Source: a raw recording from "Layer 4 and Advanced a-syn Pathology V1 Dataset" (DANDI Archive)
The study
The authors inject alpha-synuclein preformed fibrils, which seed Lewy-like aggregates, into mouse primary visual cortex (V1) and image neuronal calcium in vivo, in layer 4 at 3-6 months and in other mice at an advanced stage.

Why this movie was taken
It is one of many runs collected to follow V1 activity after injection. This live Scnn1a-Cre:GCaMP8s mouse was imaged at 4 months; the file does not say whether it got fibrils or was a control. The run is labelled DG, read as drifting gratings; stimulus times are not stored. Two-photon imaging of GCaMP8s, mainly in layer 4 excitatory neurons, brighter when they fire; aggregates are not labelled. Left: fluorescence. Right: same field, rise above each pixel's 30th percentile in this clip (dF/F), black 0% to white +86%; fine speckle is noise, embossed edges are tissue motion. The clip is 59.6 s from the middle of a run (raw frames 379-978 of 1500, 10 per s), 4 averaged per frame, about 0.4 s apart, so faster events are blurred. Frames were rigidly aligned; bleaching was not corrected. Scale is not recorded; orientation may be rotated or mirrored.

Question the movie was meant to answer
During a visual stimulation run, which cells, if any, change in calcium signal, when, and are changes shared between cells?

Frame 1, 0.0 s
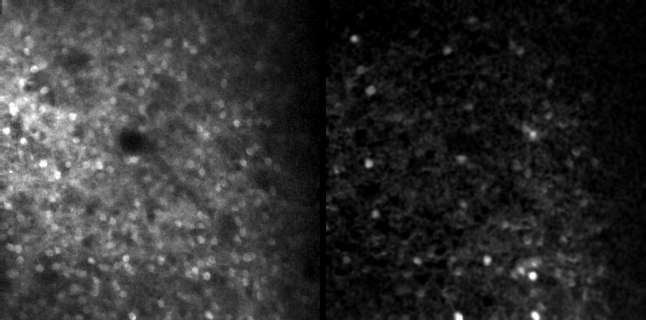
The tissue is mouse primary visual cortex, where layer 4 excitatory neurons receive thalamic input carrying retinal signals and pass it on to other cortical neurons. Hundreds of small, closely packed somata carry GCaMP8s here, set in a diffuse glow of labelled dendrites and axons. The round unlabelled gap among them is probably a blood vessel cut across. When a neuron spikes, calcium enters through voltage-gated channels, binds the sensor and brightens it, then is pumped out. In mouse V1 generally, neighbouring cells prefer different grating orientations, so a grating should recruit a scattered subset. The run asks which cells fire, when, and whether together; aggregates are unlabelled and this mouse's treatment is unknown, so no pathology can be read from it.

The network is now sparsely active. Only a dozen or two somata stand clearly above their own baseline, mostly isolated cells among quiet neighbours. The exception is a small group well away from the vessel, where one very strongly raised soma sits beside several weaker ones and hazy, slightly raised neuropil, perhaps reflecting shared local input. Because the clip starts mid-run, this calcium may come from spikes fired just before. Bright cells near the vessel-side edge with little dF/F mostly have high resting fluorescence, not necessarily more firing.

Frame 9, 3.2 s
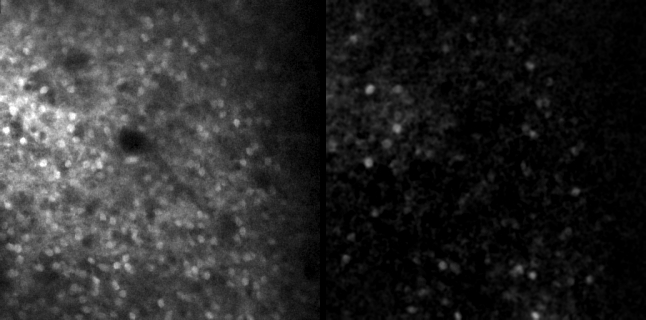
The active ensemble is winding down. The strongest soma peaks near 0.8 s, then declines step by step, to about half by 2.4–2.8 s and a third by 3.2 s, and its neighbours weaken over the same period. An isolated active cell nearby is lost too. GCaMP8s normally decays within a fraction of a second after a few spikes, so a peak after the clip has begun and a decline spread over two seconds suggest firing that continues and then tapers, and make my earlier idea of calcium left over from before the clip less likely for these cells.

A second cluster, beyond the vessel, is strongest around 0.4–1.2 s and fades sooner, so the groups are not locked together. By 3.2 s the neuropil on this side is quieter too, while several somata and faint haze are raised in the densely labelled tissue across the vessel. This may be activity passing to another subset as shared drive changes, but tissue motion at 1.2–2.8 s makes weak changes uncertain, and no stimulus time is available to link to them.

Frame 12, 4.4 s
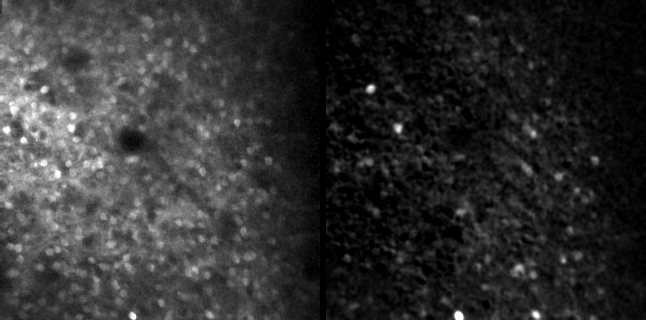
A mixed subset of neurons is being recruited while others drop out. The soma at the far edge of the field, bright at the start of the clip and weak by 3.2 s, fires again: it is strong by 3.6 s and stays among the strongest at 4.4 s. Two somata in the densely labelled tissue also brighten, most clearly by 4.0 s, so these three rise at roughly the same time despite lying far apart. Calcium entry is probably outpacing clearance as they keep firing. A third soma in the dense tissue fades after 3.6 s, so neighbours do not follow one time course, as expected if their inputs or tuning differ.

The faint haze in the dense tissue does not persist, which weakens my idea of activity passing to that side. Instead, several somata and the neuropil on the other side of the vessel rise by 4.4 s. This could be renewed shared input, but embossed edges show tissue motion, so the diffuse part is uncertain; the strong compact somata are safer evidence.

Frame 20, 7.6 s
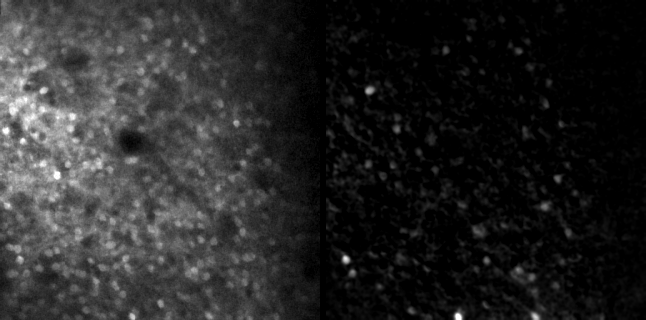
The active ensemble turns over cell by cell while its shared background rises and then collapses. Of the three somata that rose together by 4.0 s, the far-edge cell stays near its peak throughout. One dense-tissue cell peaks again near 5.6 s and then declines slowly, and the other loses about a quarter of its signal by 4.8 s but fades to less than half only by 7.2 s. Their shared onset therefore did not mean a shared course, probably because they differ in input or tuning.

Other neurons peak in turn: one dense-tissue soma is strongest at 5.6–6.0 s, and another, across the field, at 6.0–6.4 s. Two adjacent cells, quiet at 6.4 s, are raised by 7.2 s as most others fade, so this is not simply global silencing.

Raised neuropil persists to 6.4 s, favouring shared input over motion alone, then is nearly gone by 7.2 s. That could be shared drive ending and calcium clearing, but so broad a drop could also come from a slight focus shift. The bright sliver beside the vessel may be edge motion.

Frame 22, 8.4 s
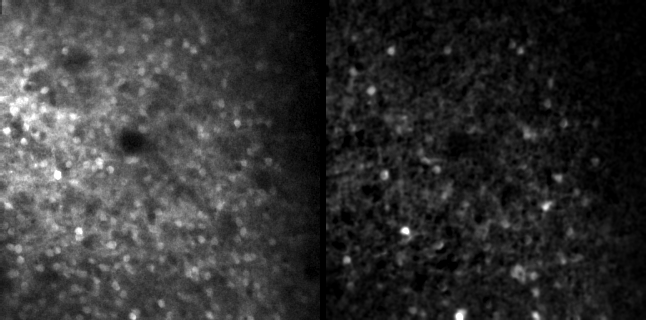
Firing passes to a new set of scattered neurons while a diffuse background returns. A soma between the vessel and the far edge, quiet at 7.6 s, appears by 8.0 s and is among the strongest by 8.4 s. It also brightens in raw fluorescence, so it was probably recruited into a burst, with calcium entering faster than it is cleared. Two other somata, one in the dense tissue and one beyond it, stand out only by 8.4 s, while a cell across the vessel climbs steadily. Meanwhile the adjacent pair that had risen by 7.2 s fades, one cell faster than the other, and the far-edge soma stays high. The recruits are far apart and staggered, which fits individual tuning or inputs better than local spread.

The neuropil haze is back by 8.0 s and persists, sparing the vessel. This may be renewed shared input, but so quick and broad a return, with motion edges, also fits tissue settling back into focus, so the earlier collapse is not secure evidence that drive ended.

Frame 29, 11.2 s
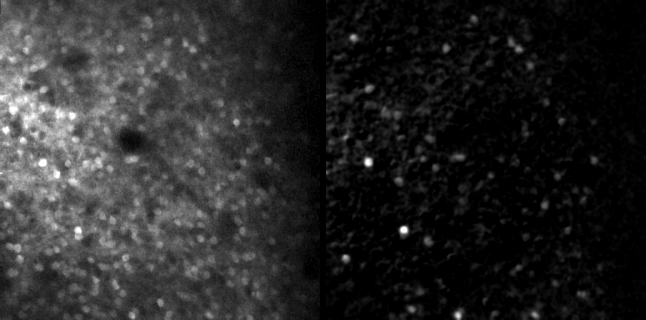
Firing is sustained in a few neurons while others pass through shorter active phases. The soma recruited at 8.0–8.4 s stays among the strongest to 11.2 s. Because GCaMP8s normally decays quickly, this favours repeated spiking over slow clearance from one burst. The far-edge cell also stays high, losing about a third of its signal in the last 0.8 s, while the cell across the vessel that had been climbing holds to about 9.6 s and then fades.

Two well-separated somata along another margin brighten together by 9.6 s, remain raised at 10.4 s and decline by 10.8 s. They share both onset and decline, unlike the earlier trio, so common input or similar tuning is plausible, though one episode cannot establish it. A dense-tissue soma is recruited by 10.4 s and is stronger at 11.2 s. The stronger of the adjacent pair from 7.2 s also fires again, peaking at 11.2 s.

The neuropil haze drops abruptly at 11.2 s, as it did near 3.2 and 7.2 s. Lows spaced about 4 s apart, with one cell firing again after the same interval, suggest a repeated input, perhaps successive stimulus trials. Embossed motion at 10.8 s still leaves room for a tissue contribution.

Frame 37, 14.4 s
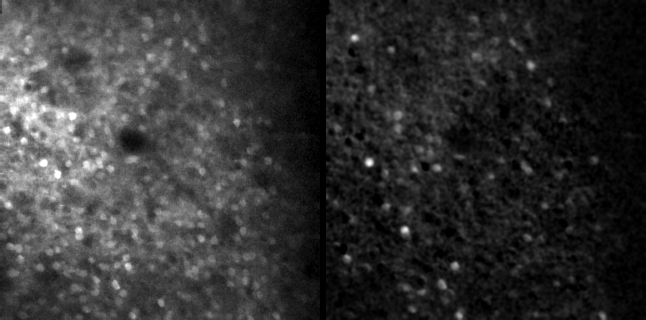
The neurons show that sustained firing can ebb and resume while other cells take brief turns. The soma recruited at 8.0–8.4 s declines steadily from 11.2 s to about 40% of its signal at 13.2 s, then climbs back to about three quarters by 14.0 s. Its calcium was probably being cleared as spiking slowed, then refilled by a second burst. The dense-tissue soma stays high throughout, and the far-edge cell holds until about 13.6 s before weakening, so the dip was not global.

Early in that decline, a soma inward of the far-edge cell jumps to near its peak by 12.0 s, and two others farther along that side are raised over the same steps. The first loses half of its signal over the next 1–2 s and the others weaken more slowly, again suggesting shared input with different durations, although embossed motion weakens the case.

Neuropil signal returns from 14.0 s, strongest on the side opposite the far edge, as a few somata there and near the vessel rise. Renewed shared input is possible, but new dark pits beside cells point partly to tissue displacement.

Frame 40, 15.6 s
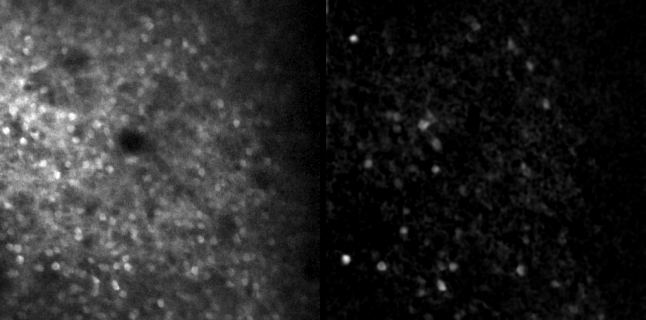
Firing shifts to a new set of neurons as the earlier strong cells quiet. The brightest dense-tissue soma at 14.4 s declines stepwise to a weak signal by 15.6 s, so its long active phase is ending, probably as spiking slows and calcium clearance catches up. Two other somata, well away from the vessel, both jump by 14.8 s. One fades by 15.6 s while the other remains among the strongest, so a shared onset again leads to different durations. The persistent one also peaked near 7.2 and 11.2 s, so it fires again after another interval of about 4 s, as a cell answering a repeated stimulus would.

Two neighbours beside the vessel then follow in sequence: one rises by 15.2 s, and a brighter one with an irregular outline by 15.6 s, when another isolated soma also appears near the sustained cell. The outline may include a labelled dendrite or an adjoining cell. Local shared input is possible for this pair, but one staggered episode cannot show it.

The neuropil haze fades over about a second while new cells still brighten, so its loss is not general silencing. This low also comes about 4 s after the previous one, which favours a timed input over a chance return of displaced tissue.

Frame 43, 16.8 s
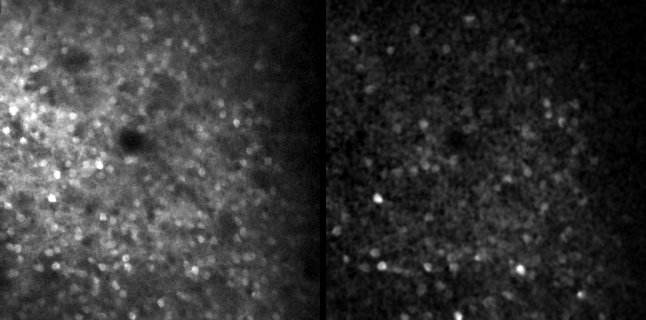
The ensemble turns over again, with separate neurons recruited one after another as the background rises. A soma well away from the vessel, weak at 15.6 s, is among the strongest by 16.0 s and stays high, so it probably keeps spiking. Over the same step, one of the strongest earlier cells drops sharply, as expected if its firing slows and calcium is cleared. Another soma appears near the lower margin by 16.4 s and is already weaker by 16.8 s, whereas a dense-tissue cell goes from quiet to very bright between those frames, also in raw fluorescence, fitting a burst.

The pair beside the vessel diverges: one fades while the other persists as a compact soma. The brighter cell's irregular outline was therefore transient, either a briefly active neighbouring structure or motion.

Neuropil haze builds through 16.8 s, when a short row of weak somata near the vessel also rises. Embossing is strongest at 16.0 s and then eases, which favours shared input, though a focus shift remains possible.

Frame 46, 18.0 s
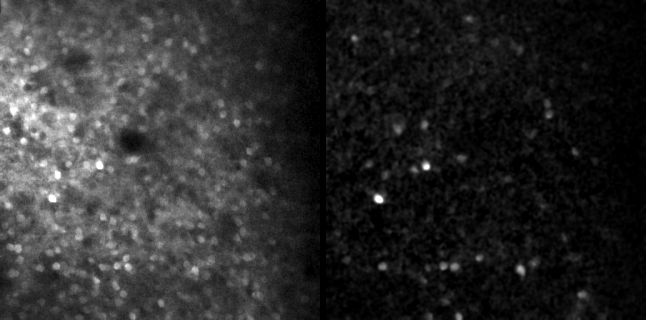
Activity concentrates into fewer neurons as the shared background subsides. In the short row near the vessel, several somata are weakly raised together until 17.2 s. One then brightens sharply by 17.6 s and more by 18.0 s, also in raw fluorescence, while an adjacent cell stays weak and the others mostly fade. They may share a weak input that drives only one into a burst, perhaps because its tuning matches better. The dense-tissue soma that jumped at 16.8 s stays near its peak, so it is probably still spiking.

Turnover is also local among a line of cells farther from the vessel. One declines after 17.2 s as a near neighbour rises and holds, and a third appears between them only at 18.0 s.

The neuropil haze persists at 17.2 s, thins at 17.6 s and has about halved by 18.0 s. This stepwise loss without strong embossing fits waning shared input, although slow focus drift could contribute.

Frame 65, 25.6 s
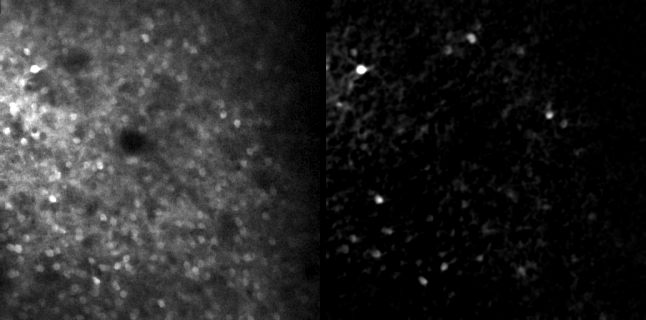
The network hands its strongest firing from neuron to neuron while an earlier one pauses and restarts. The dense-tissue soma that peaked at 18.0 s falls by 19.2 s, nearly disappears at 23.2 s, then brightens again through 25.6 s, probably because calcium cleared during a lull before spiking resumed. Motion smears its surroundings at 23.2 s, so the depth of that lull is uncertain. The burst near the vessel subsides and does not regain its strength. Between them, a soma touching the cell recruited at 12.0 s climbs from 21.2 s, leads the field around 22.4–22.8 s and then declines gradually.

Two neurons along the opposite margin overlap in turn: the first is strong from 19.6 to 23.2 s and gone by 25.6 s, while the second is raised by 21.6 s and persists. A dense-tissue neuron, quiet at 23.2 s, is active by 24.4 s and the strongest by 25.6 s, also in raw fluorescence, fitting accelerating spiking.

The cell that had peaked every 4 s does so once more near 19.6 s. The neuropil haze is high at 19.2 and 21.6 s but low near 19.6–20.4 and 23.2 s, so the lows keep an interval of about 4 s. That regularity weakens slow focus drift as the cause and favours fluctuating shared input.

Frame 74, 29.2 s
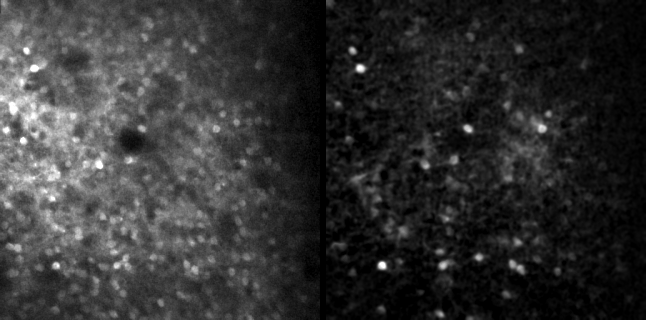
Activity moves between local groups of neurons, and a previously silent soma bursts to become the strongest in the field. The dense-tissue cell that led at 25.6 s weakens but stays high to 29.2 s, and its neighbour strengthens gradually beside it, while another dense-tissue soma fades over 1–2 s. Along one margin, several somata peak around 28.0 s, including a close pair with hazy neuropil and a third cell nearby, and then weaken. Along the same margin, an isolated soma that was silent at 27.6 s is bright by 28.0 s, peaks at 28.4 s and remains high, also in raw fluorescence, so it probably keeps spiking.

A soma bordering the vessel, quiet at 28.0 s, is strongly active by 28.8 s. By 29.2 s two others near the vessel and one farther across the field join it. In the dense tissue, a branched thin process brightens at 28.4–29.2 s without an equally bright soma, probably a dendrite whose cell body lies outside the imaging plane.

Neuropil around the farther cell begins rising at 28.8 s and forms a distinct patch at 29.2 s. Its confinement favours local shared input, whereas the wider haze at 29.2 s, with dark pits, and the streaked haze at 27.2 s may be tissue motion.

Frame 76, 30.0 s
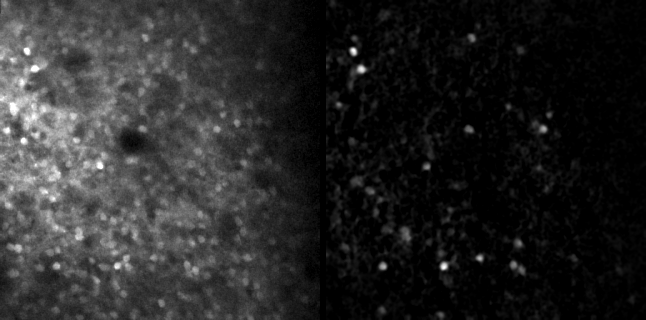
The network loses its shared background while firing is handed between neighbouring cells. The neuropil patch around the soma across the field thins at 29.6 s and is nearly gone by 30.0 s, yet that soma stays near its peak at 29.6 s and only then weakens, so its spiking probably outlasts the local input. The vessel-bordering soma declines over both steps, and of the two cells that joined it, one disappears while the other persists, again a shared onset with different durations.

In the dense tissue, the long-active cell holds its signal and its neighbour strengthens to nearly match it, so both are probably still spiking. Along one margin, the isolated bright soma falls to about half while another sharpens into one of the strongest, also in raw fluorescence. These opposite changes argue against one field-wide cause for the somata. The diffuse drop at 30.0 s reaches almost everywhere, however, so a focus shift could contribute, and small losses in somata may partly be lost background.

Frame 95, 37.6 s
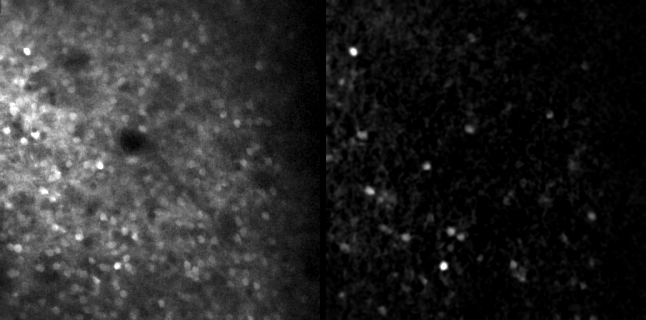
Two widely separated neurons now dominate the network while weaker partners come and go. In the dense tissue, one of the two bright neighbours fades steadily and is almost lost by 35.2 s. The other stays active and is strongest around 36.4 s, also bright in raw fluorescence, so it probably keeps spiking. The bright soma along the margin dips at 31.2 and 35.2 s but recovers each time, whereas another on that margin is gone by 32.4 s. The group across the field has also quieted.

The vessel-bordering soma nearly disappears at 35.2 s and returns by 36.4 s, when another near the vessel reappears, suggesting renewed firing. An adjacent pair closer to the margin is clear together by 35.2 s, and a dense-tissue soma strengthens more slowly.

Faint haze is broad at 33.6 s, remains mainly around one dense-tissue soma at 35.2 s, then clears there by 36.4 s while the soma persists. Local input may have ended before firing did, though an uneven focus shift remains possible.

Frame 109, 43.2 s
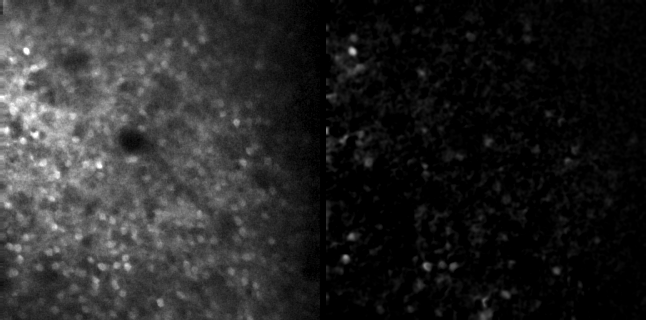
A local group of neurons gains strong new firing, then most of its members weaken together. The margin soma that had dominated declines to 40.0 s as several neighbours become faintly raised. By 40.4 s an adjacent neuron, previously quiet, is the strongest, and by 41.2 s both are bright, also in raw fluorescence, while cells just inward are raised more briefly. Such close recruitment favours shared local input, with only some cells driven into bursts.

The soma near the vessel drops out by 38.4–38.8 s and is strong again at 40.4–41.2 s, while a dense-tissue soma strengthens over the same steps; another there is lost after 39.6 s. The haze in the dense tissue at 38.4 s clears by 39.6 s without silencing these cells.

From 42.0 s the margin pair, the soma near the vessel and the dense-tissue recruit fade, whereas the long-active dense-tissue cell keeps most of its signal and is the brightest left. A broad haze accompanies the fading and thins by 43.2 s. Falling drive is possible, but cells look less sharp in raw fluorescence at 42–43.2 s, which points to movement or a focus shift, so this is not secure evidence of network-wide quieting.

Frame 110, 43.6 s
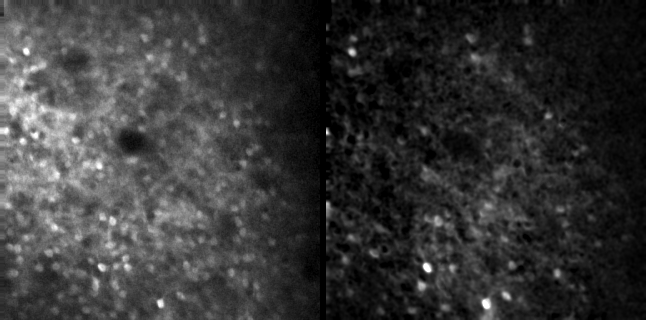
Two neurons on the same side of the vessel, well away from it, jump within one frame to become the strongest in the field. One was moderately raised at 43.2 s and the other was at its baseline. Both also brighten clearly in raw fluorescence, so they probably fired bursts that brought calcium in faster than it was cleared. A weaker recruit lies next to each of them. Their simultaneous rise fits shared input or similar tuning, but is a single episode. Of the two cells beside the first, the nearer is lost and the other stays weak, so the drive was not uniform even locally. Another soma closer to the vessel appears, while a few weak dense-tissue cells fade.

Neuropil haze returns with these bursts, adding roughly a tenth to mean fluorescence and strongest between the vessel and the new cells, which favours renewed shared input. Dark pits in the dense tissue show displacement too, so part of the haze is uncertain. The quick rebound makes the weakening by 43.2 s at most a brief lull, or partly a focus shift.

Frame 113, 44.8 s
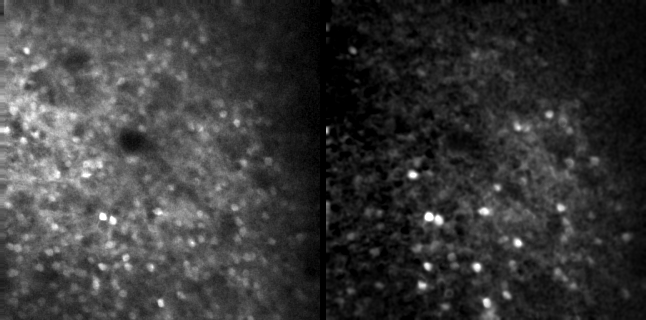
The network recruits a growing ensemble, starting with a pair of touching neurons between the vessel and the earlier burster. One of the pair was faint and the other quiet at 43.6 s, yet both jump to the strongest signals in the field at 44.0 s and stay high to 44.8 s. They remain separate bright bodies in raw fluorescence, so both probably fire repeatedly. Common input or mutual excitation could explain this, but 0.4 s frames cannot show which fired first.

Other scattered neurons follow in steps: two by 44.0 s, two more by 44.4 s, and several, including cells across the field, by 44.8 s. The two earlier bursters meanwhile decline gradually. This fits a newly effective stimulus reaching cells with different receptive fields or preferred grating phases, though stimulus times are missing. Most dense-tissue neurons do not join, and one there fades. Embossing is strong there at 44.4 s, but motion alone would not brighten these compact somata one after another.

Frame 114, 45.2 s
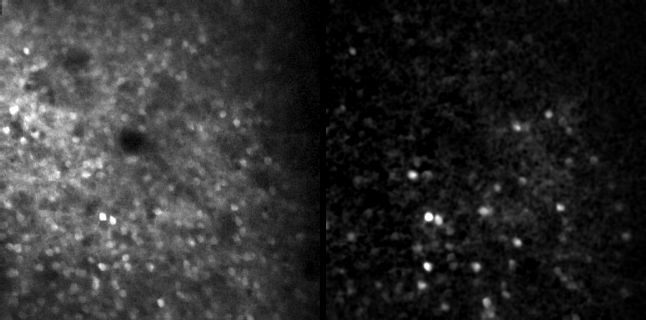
The recruited ensemble begins to wind down as its shared background collapses, but its members do not fade equally. Of the touching pair, one neuron stays near its peak while the other weakens, so their shared onset is already giving way to separate firing. Several recruits across the field dim but remain clear, and weaker cells in a short chain on that side nearly vanish. This fits slowing spikes with calcium still being cleared. By contrast, one neuron on the pair's side, farther from the vessel, holds its signal, and a faint soma among the recruits becomes slightly clearer, so the decline is not uniform.

The neuropil haze thins across almost the whole field within this one step. Waning shared input, perhaps the end of an effective stimulus phase, could explain it. However, dense-tissue cells also look sharper and embossing eases, so tissue resettling probably contributes, and small losses in somata may be partly lost background.

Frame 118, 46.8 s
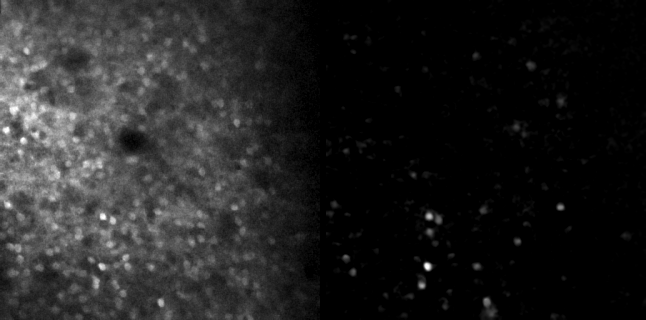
The recruited ensemble decays over about 1.5 s, but not in unison, and one late member joins as it fades. The stronger of the touching pair loses signal stepwise by 46.8 s, its partner stays weaker, and a soma near the vessel almost disappears. Spiking is probably slowing, because GCaMP8s would normally clear faster than this after a single burst. A neighbour just beyond the pair, unclear at 45.2 s, appears by 45.6 s, peaks at 46.0 s and then declines. Farther from the vessel, the neuron that had held its signal strengthens at 45.6–46.0 s and is the strongest in the field at 46.8 s, so firing narrows to a few cells. Local input could be reaching these neighbours with different timing.

Across the field, one recruit persists while others fade at their own rates. A faint neuropil patch there lasts until 46.4 s, then nearly all haze vanishes. Waning shared input fits, but motion streaks at 46.4 s make tissue resettling a likely contributor, and some somatic dimming may be lost background.

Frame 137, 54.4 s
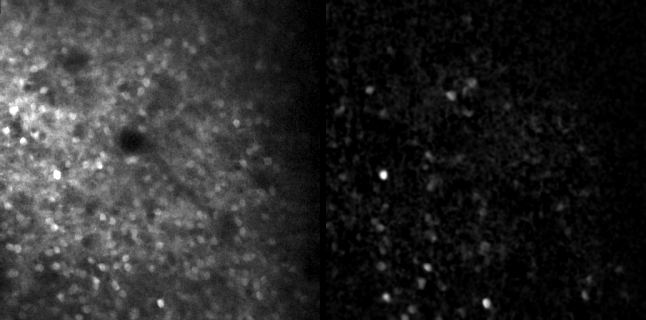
The network moves its strongest firing from the recruited ensemble to a few long-active neurons. The touching pair weakens to a trace by 49.2 s; one member brightens partly at 49.6–50.4 s and then fades again. The previous leader, farther from the vessel, is still strong at 50.4 s, about half as strong by 51.2–52.0 s, and rebounds briefly at 52.4 s. Meanwhile a margin soma, one of the two that burst at 43.6 s, recovers from a weak signal to one of the strongest by 49.2 s and stays bright to 54.4 s, so it is probably spiking repeatedly. One dense-tissue soma is bright by 49.2 s but declines to a weak signal by 54.4 s. A second, unraised at 50.4 s, becomes the strongest by 51.6–52.0 s and holds, also in raw fluorescence. By 54.4 s two neighbours near the vessel appear, possibly through shared local input.

Between 46.8 and 48.4 s fluorescence drops by about a sixth everywhere, nearly abolishing dF/F, then largely returns by 48.8 s. Cells stay sharp and keep their relative brightness, so this is not a simple focus shift. A deep lull in diffuse activity could contribute, but so even a dimming also fits less light passing through the tissue, as when blood vessels above the cells change (hemodynamic occlusion, known from two-photon imaging of mouse V1, PMC12119086).

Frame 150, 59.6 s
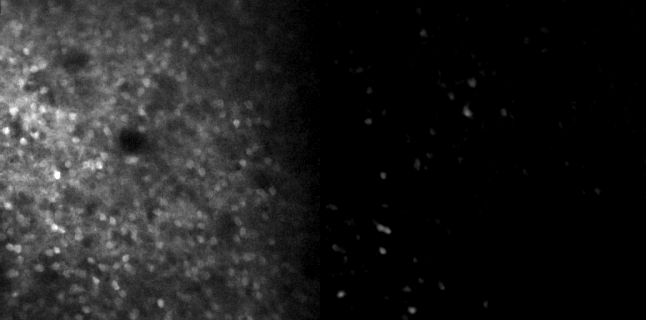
The network hands its strongest firing to a local trio as the two previous leaders run down. The dense-tissue soma that led at 54.4 s holds to about 56.4 s and then declines stepwise, while the bright margin soma fades to a trace, probably as spiking slows and calcium is cleared. Meanwhile two touching bodies farther along the dense tissue emerge by 55.6–56.0 s, and a third soma beside them jumps by 56.8 s, when thin processes leaving it, probably dendrites, light up too. All three brighten in raw fluorescence and weaken together after 58.0 s. The pair emerges while haze is low, so background alone does not explain it; shared local input is plausible.

A soma near the vessel also fires by 56.8 s, while a dense-tissue neuron brightens only briefly then. A margin cell peaks later, near 58.0 s, so recruitment is again staggered.

At 59.6 s both haze and somata drop almost everywhere, but cells stay sharp, so dimming or a lull in diffuse activity is likelier than a focus shift. Across the run, most diffuse lows have fallen about 4 s apart, and about a fifth of the somata vary at that rhythm with different timing. This suggests responses to successive grating trials, though stimulus times are not stored to confirm it.

